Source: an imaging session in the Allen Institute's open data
# Serotonin axons in motor cortex are active while a mouse licks for water that has not yet come

A thirsty mouse waits as a spout creeps toward it and starts licking before there is anything to drink. In this session, the serotonin axons running through its motor cortex became strongly active during those dry licks. When water arrived, their signal collapsed in under a second, even if the tongue kept going. When the mouse simply waited and got water on its first lick, they rose only briefly.

That is unexpected, because serotonin neurons recorded in the brainstem are known for firing during quiet waiting and again at reward. Here the axons behaved more like a signal for trying without yet succeeding, or for forceful licking. The cortical neurons around them divided the trial in a matching way, into cells for waiting, cells for dry licking and cells for water. All of this comes from one mouse on one day.

## The system and the experiment

The dorsal raphe nucleus in the brainstem is a major source of the forebrain's serotonin. Its neurons send thin, branching axons through the cortex, where serotonin can alter the excitability of nearby cells. These neurons come in many molecular types (Ren and colleagues, 2019), so the message reaching one patch of cortex need not resemble the average of the nucleus.

In this eight-month-old male mouse, raphe serotonin neurons carried a green calcium indicator targeted to their axons, and cortical neurons carried a red one. Both were imaged together for 36 minutes in a half-millimetre square of primary motor cortex, 172 micrometres deep, in layer 2/3. The field held 276 active cortical neurons (some may be dendrites) and a sparse web of axons, of which 27 stretches could be followed separately. Signals are given as percent brightening over rest, estimated indirectly for the axons by separating their light from the surrounding glow. Axonal calcium indicates firing; serotonin release itself was not measured.

The head-fixed mouse sat in a tube and worked a brain-computer interface. After a start tone, the fluorescence of one chosen cell, the conditioned neuron, moved a spout toward the mouth. If the spout arrived within ten seconds, the next lick released water. The tongue could touch the spout well before then, and those contacts are the dry licks.

The mouse earned water on 185 of 190 trials. The spout's sensitivity to the neuron was cut about fivefold after trial 28 and by a further quarter after trial 94. Median travel time rose from 1.6 to 6.3 and then 7.3 seconds. The long journeys spread waiting, dry licking and drinking apart in time, and most numbers below come from the 157 rewarded slow trials.

## The axons follow dry licking

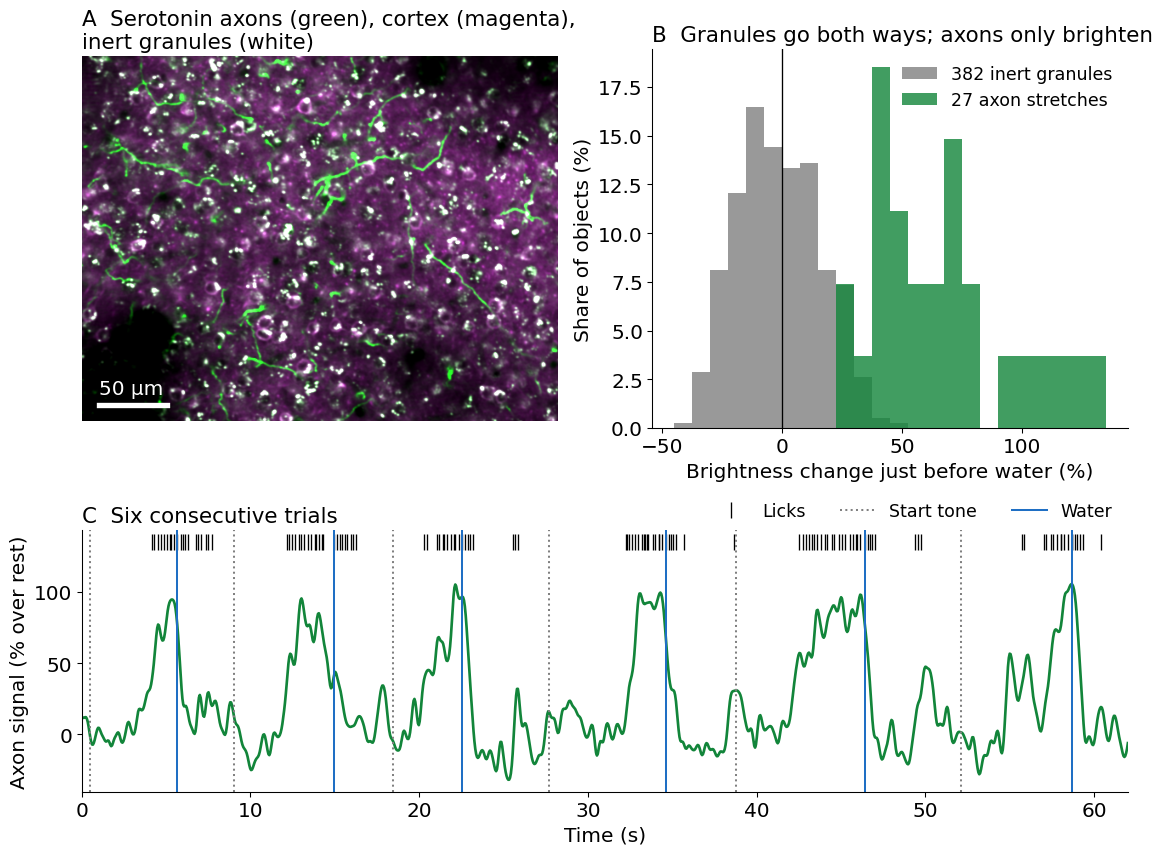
The pooled axons gave no clear response to the start tone and stayed at rest through the early wait. They rose as licking began, reaching an average of 61% over rest in the last second before water (panel C above shows six trials). Randomly shifting the recording in time never produced more than 30%.

The size of the rise depended on what the mouse did. Across trials, it correlated at 0.89 with the number of dry licks in the preceding two seconds. On 21 trials the mouse made no dry licks, and the axons stayed at 2% as the spout arrived. The animal was less eager on these mostly late trials, collecting the water after a median of 0.5 seconds instead of 0.2, but the axons were quiet even on the promptest ones. An approaching spout alone was therefore not enough.

Dry licking waned during the session, probably as thirst eased. The mouse made about 11 dry licks per trial in trials 29 to 94, six in trials 95 to 180, and only two altogether in the last ten trials. The signal before water fell in step, from 75% to 56% to 7%. The indicator had not simply worn out: a bout of dry licking evoked 55% in trials 131 to 180, against 52% in the first half of the session.

Licking also moves the brain, which could fake such a signal by bringing thin axons into focus. The tissue did shift in depth, with a time course much like that of the axons (correlation 0.59). But inert fluorescent granules in the same field, probably the age pigment lipofuscin, show what movement alone does (panel B). Of 382 granules, 46% brightened and the rest dimmed, for a mean change of −1%. All 27 axon stretches brightened, by 24% to 131%. Allowing for each stretch's sensitivity to movement left the median rise almost unchanged, at 67% instead of 64%.

The likely source is a rise in the firing of raphe neurons, driven by input related to mouth movements or to the urge behind them. The signal began to climb about a quarter of a second before the first contact with the spout. Licks that fell short went undetected, so this does not prove that the axons lead the tongue.

## Water ends the signal, even when licking continues

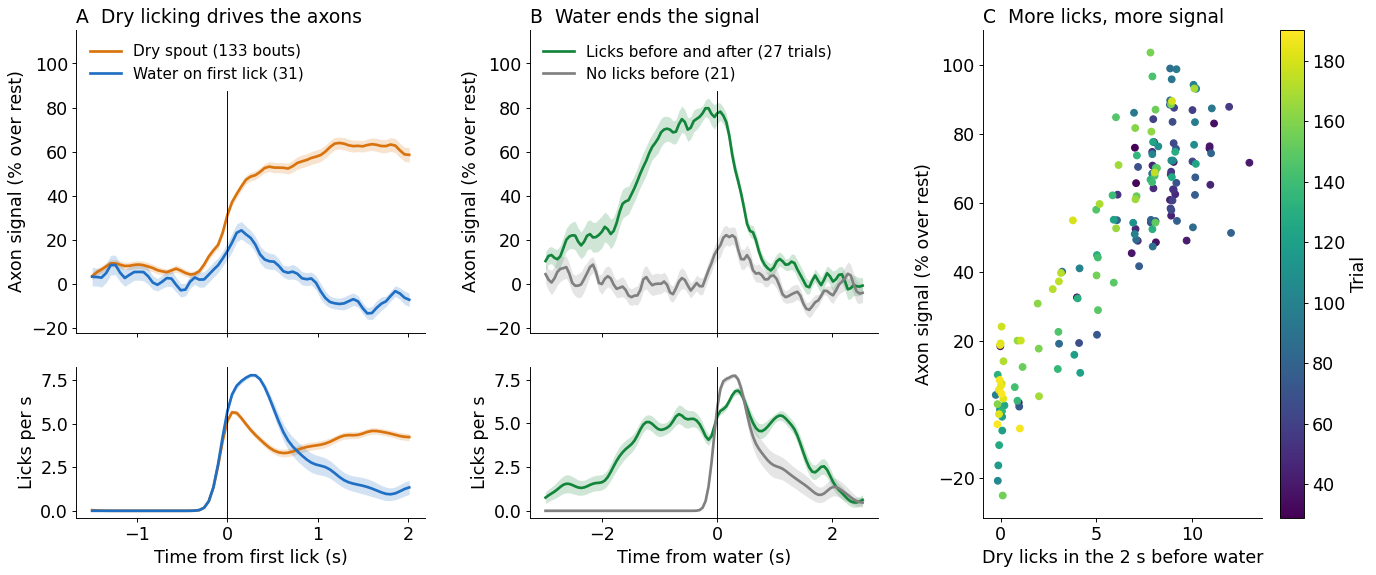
The axons did not treat all licks alike. In the first second of 133 bouts that began on a dry spout, they averaged 52% over rest. In 31 bouts whose first lick released water, they rose briefly to about 25% and averaged 11%, although these bouts contained more licks (6.1 against 4.7). Immediately rewarded bouts were commoner late in the session, but the gap held within trials 95 to 180, at 53% against 16%. In those trials both kinds of bout shifted the tissue similarly in depth, though dry bouts moved it more sideways (0.8 against 0.5 micrometres).

When water interrupted dry licking, the signal halved in about 0.4 seconds, with no sizeable reward peak first. On 27 trials the mouse carried on licking at the same rate, 4.5 licks per second before water and 4.7 after. The axons still fell from 74% to 8%. Conversely, on two missed trials in which the mouse licked persistently, they stayed at 85% to 90% after the deadline had passed.

Lick times alone predicted 40% of the moment-to-moment variation in the axons on held-out trials. Distinguishing licks before, during and after drinking raised this to 60%.

This differs from the best-known raphe recordings. In freely moving mice, serotonin neurons fired steadily while the animal waited for sucrose, whether or not it licked, and fired more when the sucrose came (Li and colleagues, 2016). There is an older precedent for a link with the mouth: a subgroup of raphe serotonin neurons in cats is strongly activated during oral movements (Fornal and colleagues, 1996).

Two mechanisms fit the present result. Water in the mouth may remove the drive to these raphe neurons, or inhibit them, because the goal has been reached. Alternatively, the neurons may follow the force of the movement, since stretching for a distant spout is a larger act than lapping from a near one. Distance cannot be the whole explanation. When the mouse returned to the already delivered spout for three or more licks after drinking, the axons rose by 35 percentage points (20 counting briefer returns), compared with 46 for dry bouts during the approach and 10 for rewarded bouts. Yet the depth shift vanished after water even when licking continued, and tongue contacts shortened from 80 to about 55 milliseconds, which suggests that the licks became gentler. Tongue and jaw movements were not measured, so both explanations remain open.

## The axons rise together but differ after the reward

The dry-lick signal was broadcast across the field. Axons in its left and right halves fluctuated together (correlation 0.85), and distant stretches were as alike as neighbouring ones. Nearly every stretch responded more to dry bouts than to rewarded ones.

After water they parted ways. One to two seconds after the reward, 11 stretches remained above their level during the early wait and at least seven had dropped below it, with values from −26% to +60%. These differences repeated between alternate trials (correlation 0.89) and did not mirror the local cortical signal. Most of the elevated stretches were still falling from their dry-lick level. Only one or two resembled the published reward response, the most persistent responding almost as much to rewarded bouts as to dry ones, 49% against 58%.

A plausible reading is that several raphe neurons supply this patch, sharing an input during dry licking but receiving different inputs during drinking. Calcium may also clear more slowly from some branches. Many stretches could belong to the same cell, and the number of parent neurons is unknown.

## The cortex divides the trial among three groups

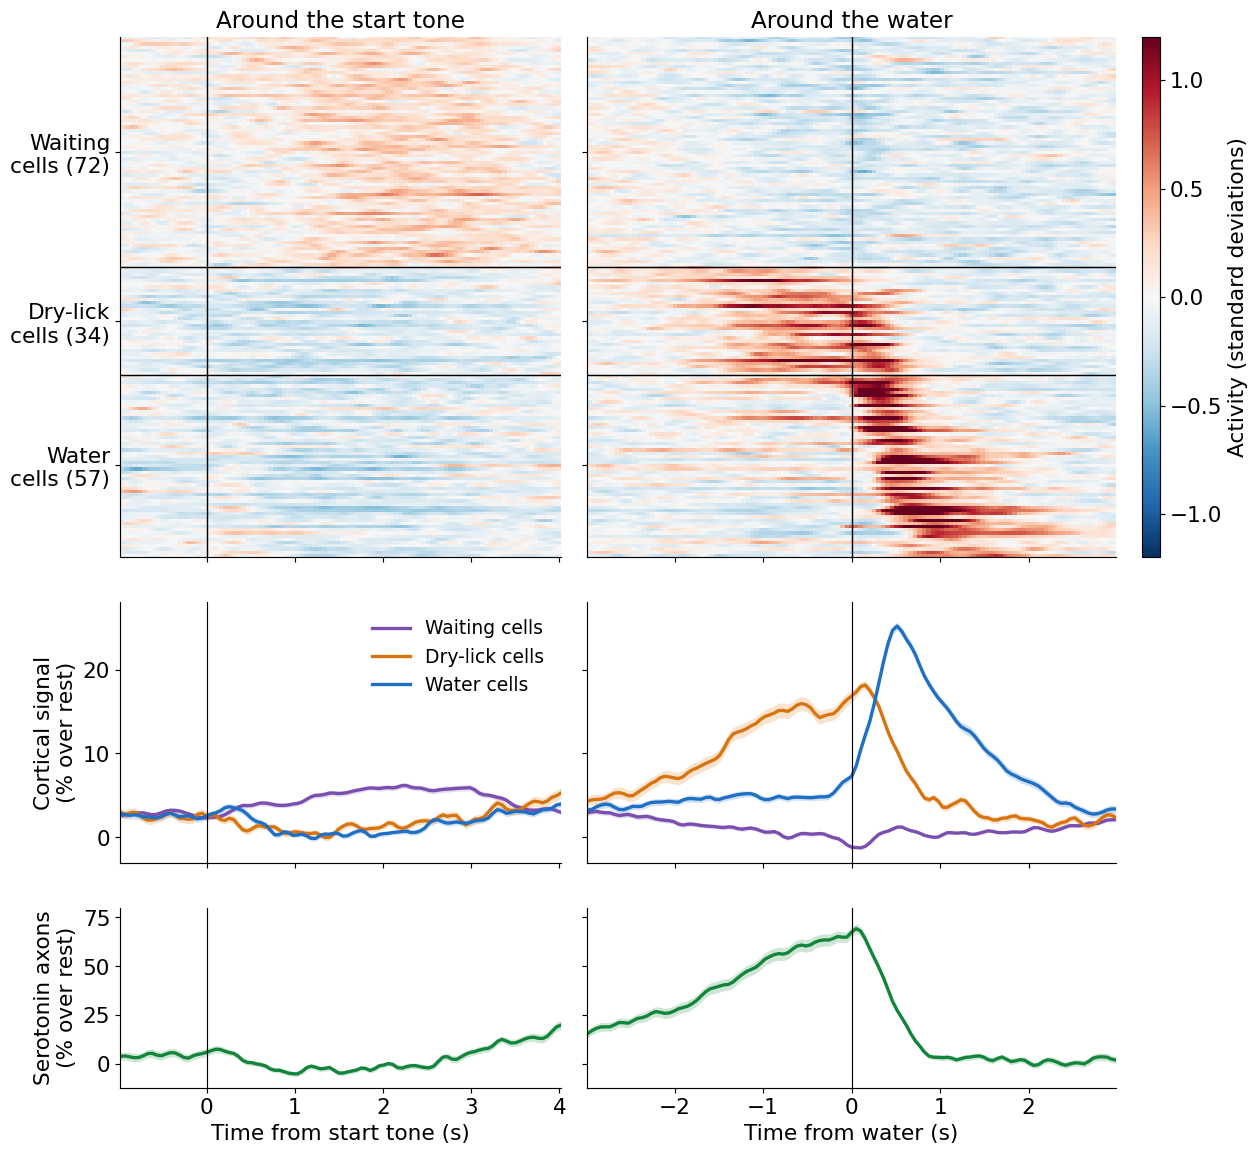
Of the 276 cortical neurons, 163 (59%) were reliably more active in some part of the trial, where chance would give fewer than one. The heat maps show them ordered using half of the trials and displayed using the other half.

Seventy-two waiting cells (26% of all neurons) were most active 1 to 3.5 seconds after the tone. Each contributed only occasionally, producing 2.4 large calcium bursts per minute in that period against 0.5 just before water. Thirty-four dry-lick cells (12%) preferred the last second and a half before water, at 5.2 bursts per minute against 0.8 during the wait. Fifty-seven water cells (21%) peaked just after the reward, at 9.3 bursts per minute against 1.0 during the wait.

For 93% of these cells, the preferred period was the same on odd and even trials. After allowing for tissue movement and the glow of surrounding fibres, 153 of the 163 kept their preference. Six of the ten exceptions were dry-lick cells, so that count is the least secure. The boundary between dry-lick and water cells is also gradual: about 40% of dry-lick cells, and the group's average, peaked at or just after the rewarded lick.

The groups were loose teams. Pairs within a group correlated at only 0.06 to 0.11 on average, and waiting cells were slightly opposed to the other two groups (−0.03). They were intermingled in the tissue, apart from a faint tendency of waiting cells to neighbour one another. Neighbouring neurons may draw on different long-range inputs, for instance about the approaching spout, the licking command and sensation from the mouth.

## Dry-lick cells and axons follow the same behaviour

The dry-lick cells were the closest cortical counterpart of the serotonin axons. Their combined activity before water correlated with the axon signal at 0.90 across trials. It faded as the mouse gave up dry licking, and it too fell after water when licking continued, from 19% to 5%. Neither led the other measurably, although the two indicators differ in speed. The cells were less selective than the axons at the start of a bout, bursting about as often in the first half second whether or not water came.

The agreement comes largely or wholly from both following the same behaviour. Among 99 trials with vigorous licking, the correlation left after allowing for lick count, tissue movement and time in the session ranged from 0.09 to 0.45, depending on the time window. Inert granules reached 0.31 in the same comparison, so this is no firm evidence that serotonin acts on these cells. A shared input related to licking is the simplest guess.

The waiting cells ran opposite to the axons from moment to moment (correlation −0.46), which invites the idea that serotonin silences them. The evidence is weak. They peaked about two seconds after the tone whether licking began early or late. When it began late, they had already declined from 6% to 4% by five seconds, with the axons still near rest. When it began early, they were back at rest by then. Licking therefore accompanies their final shutdown, but among vigorous trials a larger axon signal did not consistently predict lower activity. Local inhibition recruited by movement could explain this just as well.

## Water starts a cortical sequence, with or without dry licking

As the axons fell quiet, the water cells came on in a consistent order. Early cells reached half their peak 0.1 seconds after the reward, the median cell at 0.36 seconds and late cells at 0.7 seconds. The order repeated between alternate trials (rank correlation 0.79) and between the two halves of the slow trials (0.65).

Of the 57 cells, 46 responded more to a rewarded bout than to a dry one. Their response in the first second did not need the serotonin rise that usually preceded it. On trials without dry licks it was 17%, about the same as on other trials, and across trials it was unrelated to the size of the axon signal (0.10). It also held steady, at 18% in trials 39 to 94 and 19% in the last ten, when the dry-lick cells and axons were almost silent before water. The later activity, 0.5 to 2 seconds after water, did shrink by about 40% in those last trials, when the mouse stopped licking sooner.

Motor cortex thus contained one pattern that varied with the animal's eagerness and another that started whenever water came. The sequence probably follows the stages of drinking, from contact with the drop to gathering and swallowing it. Nothing here shows that it encodes the value of the reward.

## The conditioned neuron did not need to learn

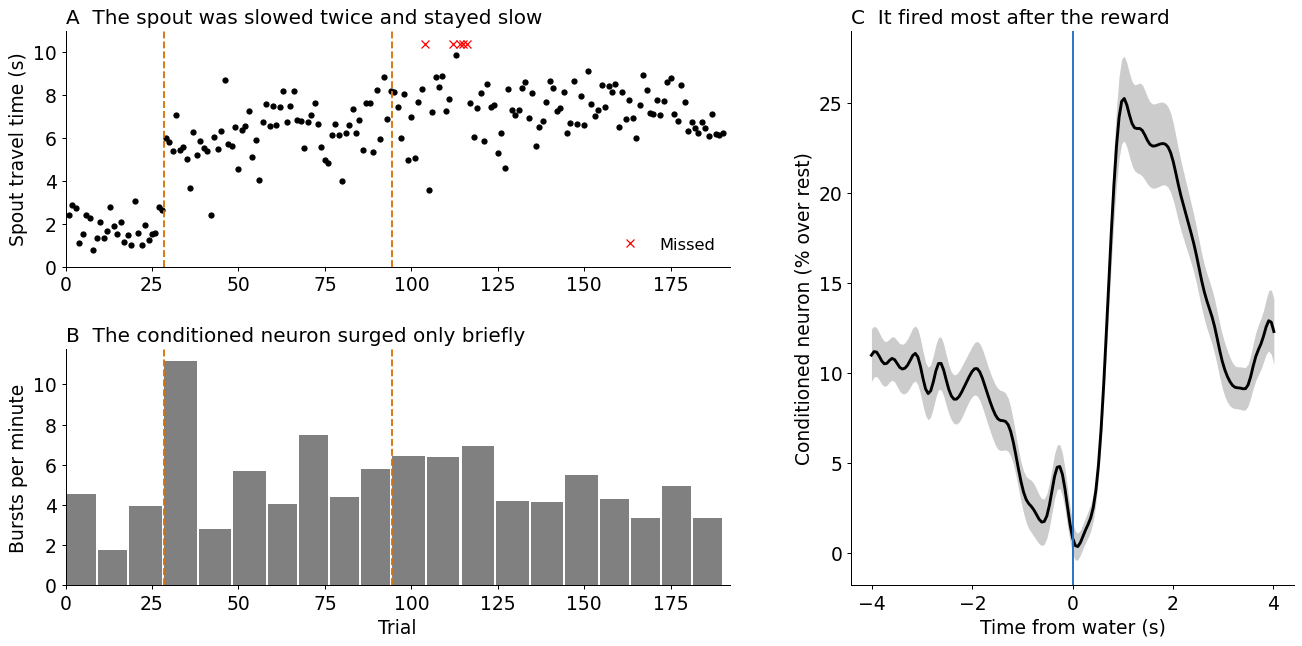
In this task, mice typically raise the conditioned neuron's activity within tens of trials, and its bursts deliver the spout just before reward (Daie and colleagues, 2026, preprint). This session went differently, despite 97% success.

The neuron did control the spout, whose steps followed its fluorescence by roughly a tenth of a second. But the threshold for movement lay below the cell's usual brightness and was exceeded 77% of the time, so the spout crept forward on baseline glow and noise. On 93 of the 157 rewarded slow trials, the neuron produced no large burst during the journey. An approximate replay of its signal with the bursts removed still succeeded on 88% to 99% of slow trials.

The cell was in fact a late member of the water group. It burst 4.5 times per minute while the spout travelled and 11.9 times per minute between 0.5 and 2.5 seconds after water, when firing earned nothing. Its activity during the journey did not grow across the slow trials.

In the ten trials after the first slowdown, its burst rate over whole trials rose from 3.5 to 11.2 per minute, and its activity increased more than that of any other neuron, relative to each cell's variability. It then settled at 5.0 per minute, and the second slowdown brought no comparable surge. This rests on only 20 bursts, nearly half of them outside the journey, so it could be a reaction to surprise as easily as an attempt at control.

The serotonin axons showed no sign of instructing this cell. They did not rise after its bursts early in the journey, and their signal on one trial did not predict its activity on the next (−0.03). Probably the almost guaranteed reward left little pressure to change, which also makes this session a weak test of serotonin's role in learning.

## What the circuit may be doing

In this mouse, the serotonin input to motor cortex marked the time between starting to work for water and getting it. The work in question was licking, which did not move the spout. The axons followed the animal's own licking and showed no relation of that kind to the neuron that formally controlled the task.

Other experiments disagree about the use of such a signal. Stimulating raphe serotonin neurons makes mice keep trying at a depleted reward site for longer (Lottem and colleagues, 2018). In another study, stimulation lengthened waiting and inhibition shortened it, but stimulation did not prolong repeated lever pressing, nor did inhibition reduce it (Taira and colleagues, 2024). My guess is that these axons help keep an unrewarded action going and withdraw that support once it succeeds. They might instead only report how hard the mouth is working. Holding the spout at a fixed distance, withholding water at random and filming the tongue would separate the two.

